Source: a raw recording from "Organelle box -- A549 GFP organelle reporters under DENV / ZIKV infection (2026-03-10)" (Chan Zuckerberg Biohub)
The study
Live A549 human lung adenocarcinoma cells, each well carrying one GFP-tagged marker (NPM1, H2BC21, ACTB, SLC3A2 or G3BP1), were imaged in 3D every 6 h on a spinning-disk confocal, either uninfected (two replicate wells) or infected with Dengue or Zika virus.

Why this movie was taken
It is one uninfected control field (well B5) of the G3BP1 set, one of 29 control fields, for comparison with 16 Dengue and 16 Zika fields. It was not chosen for what it shows. Left: GFP-tagged G3BP1, listed as a stress-granule marker, as a maximum projection that may not span the whole cell depth; gamma 0.7, fixed contrast, brightest parts may saturate. Right: label-free phase reconstructed from brightfield, one plane. 0.353 µm per pixel. Four frames, at 0, 6, 12 and 18 h after the first; in infected wells filming began a few hours after virus was added. Cells can move, divide or detach unseen between frames. No correction for bleaching, drift or focus was added. Fields of one well may overlap and are not independent replicates.

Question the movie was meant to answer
Without virus, how are G3BP1-GFP and the cells' number, shape and arrangement distributed over 18 h, and what, if anything, changes between frames?

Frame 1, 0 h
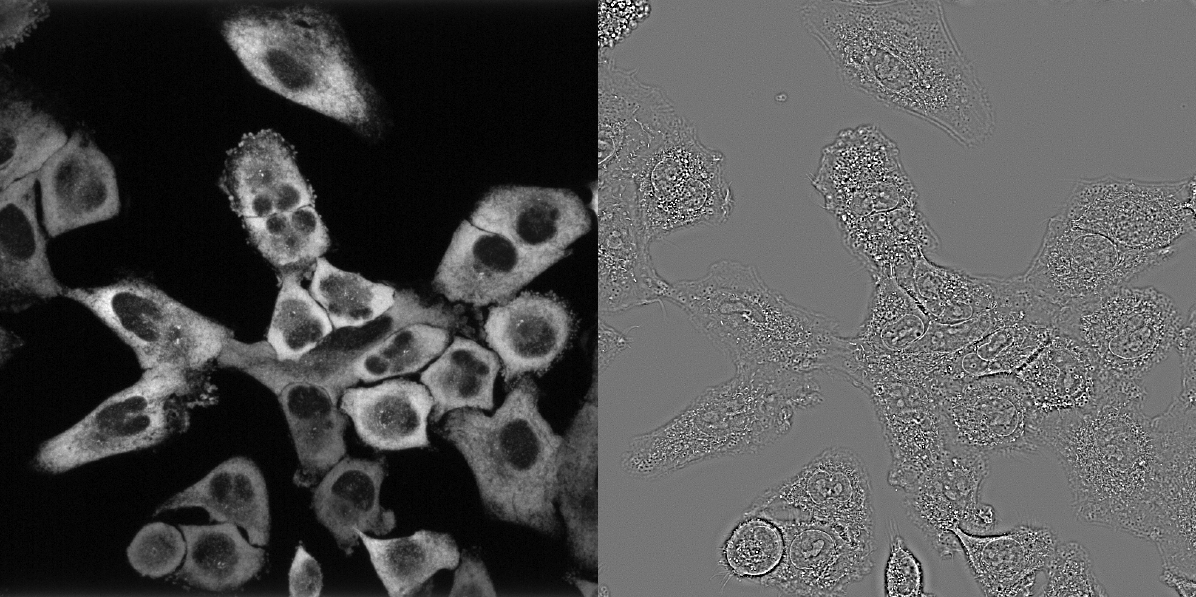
These A549 cells are an epithelial-like lung cancer line growing as loose islands with open substrate between them, so they have room to spread, crawl and divide. G3BP1 is an RNA-binding protein that normally stays dispersed in the cytoplasm. From other work, mRNA released from polysomes under stress triggers stress granules, which G3BP1 promotes (PMC10824102); flaviviruses such as Dengue and Zika are reported to interfere with this response (PMC6613768). This uninfected field shows what G3BP1 and the cells do over 18 h without virus.

The cells now look largely unstressed: G3BP1-GFP fills the cytoplasm diffusely and is largely kept out of the nuclei, which appear as dark ovals. Many cells hold a spot or a small cluster of fine puncta near the nucleus, but these are too small and faint to resemble a full stress-granule response; their identity is uncertain. Brightness differs between neighbours, probably from differing G3BP1 levels or cell thickness.

Several nuclei are lobed, and two tightly apposed, mirror-image cells each show two dark nuclear profiles, either lobes or separate nuclei. That pair carries small surface protrusions, as re-spreading sisters often do, and an elongated cell has a ruffled edge. One cell in the lower island is round, but its centre is still low in G3BP1 and a smooth nuclear outline shows in phase, so its nucleus is probably intact: it may be loosely attached or about to enter mitosis.

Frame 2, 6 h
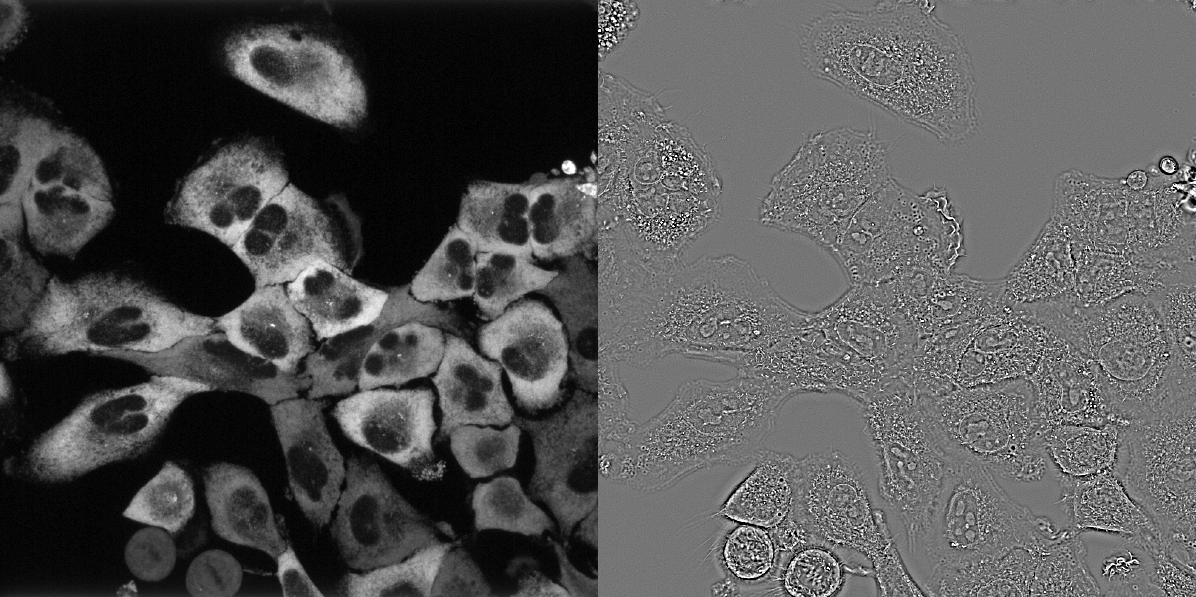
Without virus, the cells keep G3BP1 dispersed while they crawl, spread and divide. G3BP1-GFP still fills the cytoplasm around dark nuclei, and the juxtanuclear puncta remain small, so no broad stress-granule response has appeared.

The lower island now has two rounded, dim cells in mitosis: their large nuclei are gone, G3BP1 has spread through the cell, and a narrow dark band crosses each one, as chromosomes gathered at or near a metaphase plate would exclude it. The clearer band is about 12 µm long. If one is the round cell of 0 h, it has lost its nucleus since then, so no prolonged arrest need be invoked.

Division probably also explains matched neighbours elsewhere. At upper right four cells sit where two were, in two pairs with facing lobed nuclei. At upper left one cell with a single nucleus has given way to two, nuclei facing across a fresh boundary, and the dim strap-like cell of the middle is now two dim cells with lobed nuclei. No cleavage was seen, so immigration stays possible for some.

The compact upper pair has flattened and lost its small surface protrusions, and one cell extends a thin, ruffled lamella, which suits actin-driven spreading, perhaps of sisters re-adhering. Each still shows two nuclear profiles. The lower elongated cell at left has swapped its ruffled end for a smooth, tapered one, as in a retracting or reorganizing edge. Intense small bodies at upper right are probably cell fragments.

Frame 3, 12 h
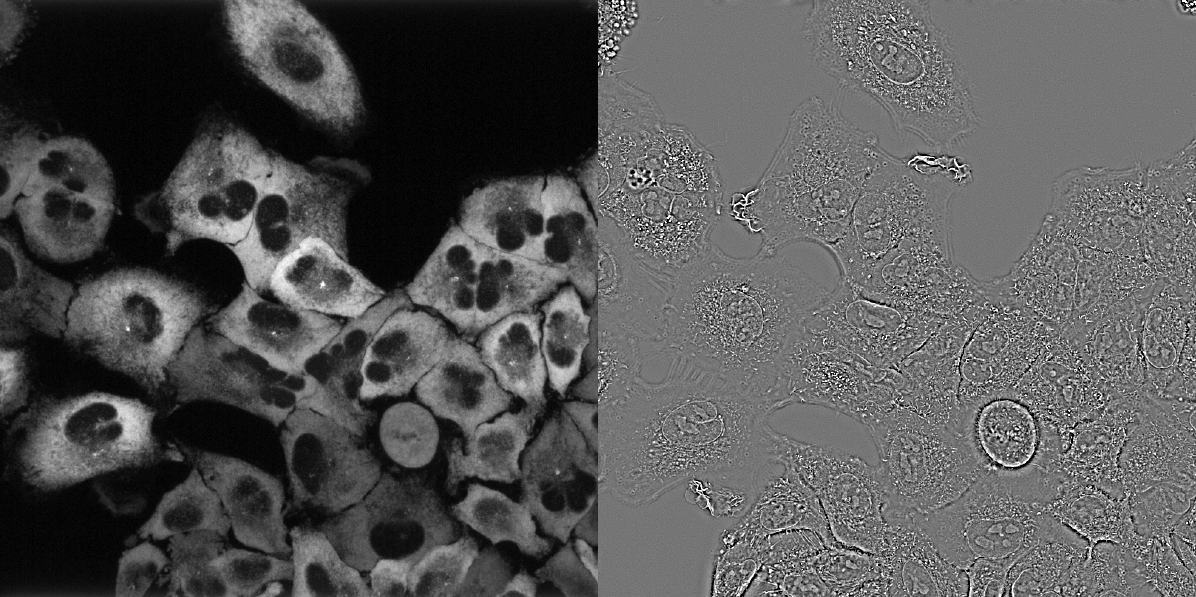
The uninfected cells go on multiplying and closing ranks, with G3BP1 still dispersed in the cytoplasm. Both mitotic cells of the lower island are gone and several small, flat cells fill that area, as expected if they completed division and re-spread, though detachment and immigration cannot be excluded. On the right, two small, bright cells lie where one larger one did, probably daughters.

A cell further in has rounded up and is in metaphase or close to it: it has no dark nucleus, and a thin G3BP1-poor band, probably the chromosome plate, crosses its middle. It lies where a bright, flat cell was at 6 h and is probably that cell; its G3BP1 now looks about half as bright, and its puncta are gone.

The lower elongated cell has withdrawn the tail that tied it to the island, while its upper neighbour has broadened. Other cells have spread around the open substrate, nearly enclosing it. The upper pair now ruffles on opposite sides, suggesting actin-driven spreading outward.

Several cells show one compact G3BP1 spot beside or within a nuclear indentation. That position suggests the centrosome region, but no marker tests this, and scattered stress granules remain absent.

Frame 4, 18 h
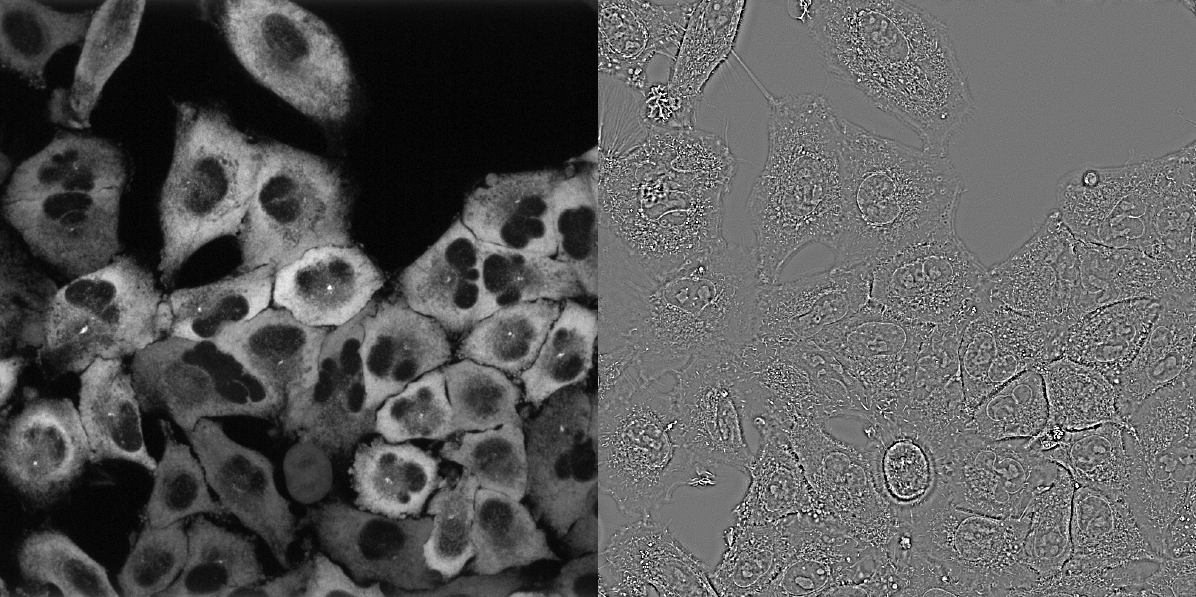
The uninfected island goes on filling in, through division plus crawling, without building a broad stress-granule response. The movie's clearest division is under way: a dim cell that was flat at 12 h has rounded and slightly elongated, with no nucleus but two parallel G3BP1-poor bands about 9 µm apart. These are most likely the two chromosome sets separating in anaphase; no cleavage furrow is evident yet.

The metaphase cell of 12 h is gone. Two bright cells with lobed nuclei now lie near its place, as expected of its daughters, and their G3BP1 is again close to the brightness of the flat cell seen there at 6 h. At left, four smaller cells occupy the ground of the two broad ones, several with indented or lobed nuclei and a compact spot; both broad cells may have divided, though inward crawling also fits. A further cell has appeared on the bare substrate below them.

The upper pair has lost both ruffles, so these did not lead to sustained outward spreading; its left cell instead sends a tapered process back toward the island. A thin strand links that cell to a slender newcomer above, perhaps a retraction fibre. The pair's nuclei now look single, one cleft, favouring lobes over separate nuclei.

Compact juxtanuclear G3BP1 spots remain. One bright cell keeps its spot across both frames, suggesting a stable structure, though continuity between frames is unseen.

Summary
In these A549 cells, division adds cells and actin-driven spreading probably settles them onto open substrate, while G3BP1 stays dispersed in the cytoplasm. From other work, release of mRNA from polysomes triggers stress granules (PMC10824102), so this is the state expected while most mRNA is being translated.

At 0 h the cells form loose islands, with G3BP1-GFP largely excluded from their nuclei. By 6 h two rounded cells in the lower island carry metaphase-like chromosome bands, the upper pair has flattened, and paired cells with facing lobed nuclei have replaced single ones at upper right, upper left and in the middle. By 12 h the two mitotic cells have been replaced by small, flat cells, and another cell is in metaphase or close to it. By 18 h two bright cells lie near that one's place, and a further cell shows two separated bands, as in anaphase.

Division is therefore the likeliest source of the crowding. No furrow was caught, and immigration may contribute. The upper pair's ruffles come and go without sustained outward spreading. Many cells hold juxtanuclear spots or fine puncta, but no broad stress-granule response appears.

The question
The movie answers this partly. All four frames show G3BP1 diffuse in the cytoplasm and low in nuclei, with overall brightness nearly constant and stable differences between cells. Bright compact spots stay at roughly 10 to 13 in the field, never in a scattered cluster. Mitotic cells show an even signal apart from their chromosome bands.

Counting partial cells at the edges, numbers rise from about 30 to about 45, and covered area from about 46 to 70% of the field. Area per cell therefore stays near 600 to 650 µm²: presumed daughters start small, but the population does not shrink on average. The islands become a more continuous sheet, leaving open substrate mainly at the top.

Six-hour gaps hide divisions, losses and short-lived granules, and one field cannot represent all controls. Two other uninfected fields checked, one from each well, also lack clustered bright granules at 6 to 18 h, whereas one Dengue and one Zika field develop many by 12 to 18 h. This is a small comparison, but it shows that such granules would have been visible here.

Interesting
1. Nuclei may re-form lobed after division and smooth slowly. The right-hand pair has mostly smooth nuclei at 0 h, whereas the four cells there at 6 h have lobed ones, still lobed at 18 h; the new pair at upper left does the same. The upper pair's nuclei instead become simpler by 18 h. Incomplete merging of chromosome groups or a weak lamina could explain this. Confidence is moderate; filming H2B and lamin every few minutes would test it.

2. Single juxtanuclear G3BP1 spots, some elongated at 18 h, could be centrosome-associated, a small aggregate or a GFP-tag artefact. Similar spots occur in the other fields checked, even at the first frame, so they are probably a feature of this cell line. Their presence is fairly sure, their identity is not. Staining for pericentrin, a ciliary marker and endogenous G3BP1, plus cycloheximide to dissolve true stress granules, would separate these.

3. G3BP1 may dim reversibly at mitosis. A bright flat cell at 6 h appears to become the metaphase cell of 12 h at about half its brightness, and the presumed daughters at 18 h are nearly as bright as before. Mixing with former nuclear volume would halve the signal only if the nucleus filled about half the cell, so cell thickness, limited projection depth or a real fall in G3BP1 may add to it. Reports differ on whether cells swell (PMC7423972) or shrink (PMC2198941) at mitosis. Confidence is low to moderate, as the lineage is inferred; full-depth imaging with a DNA dye and total G3BP1 per cell would decide.

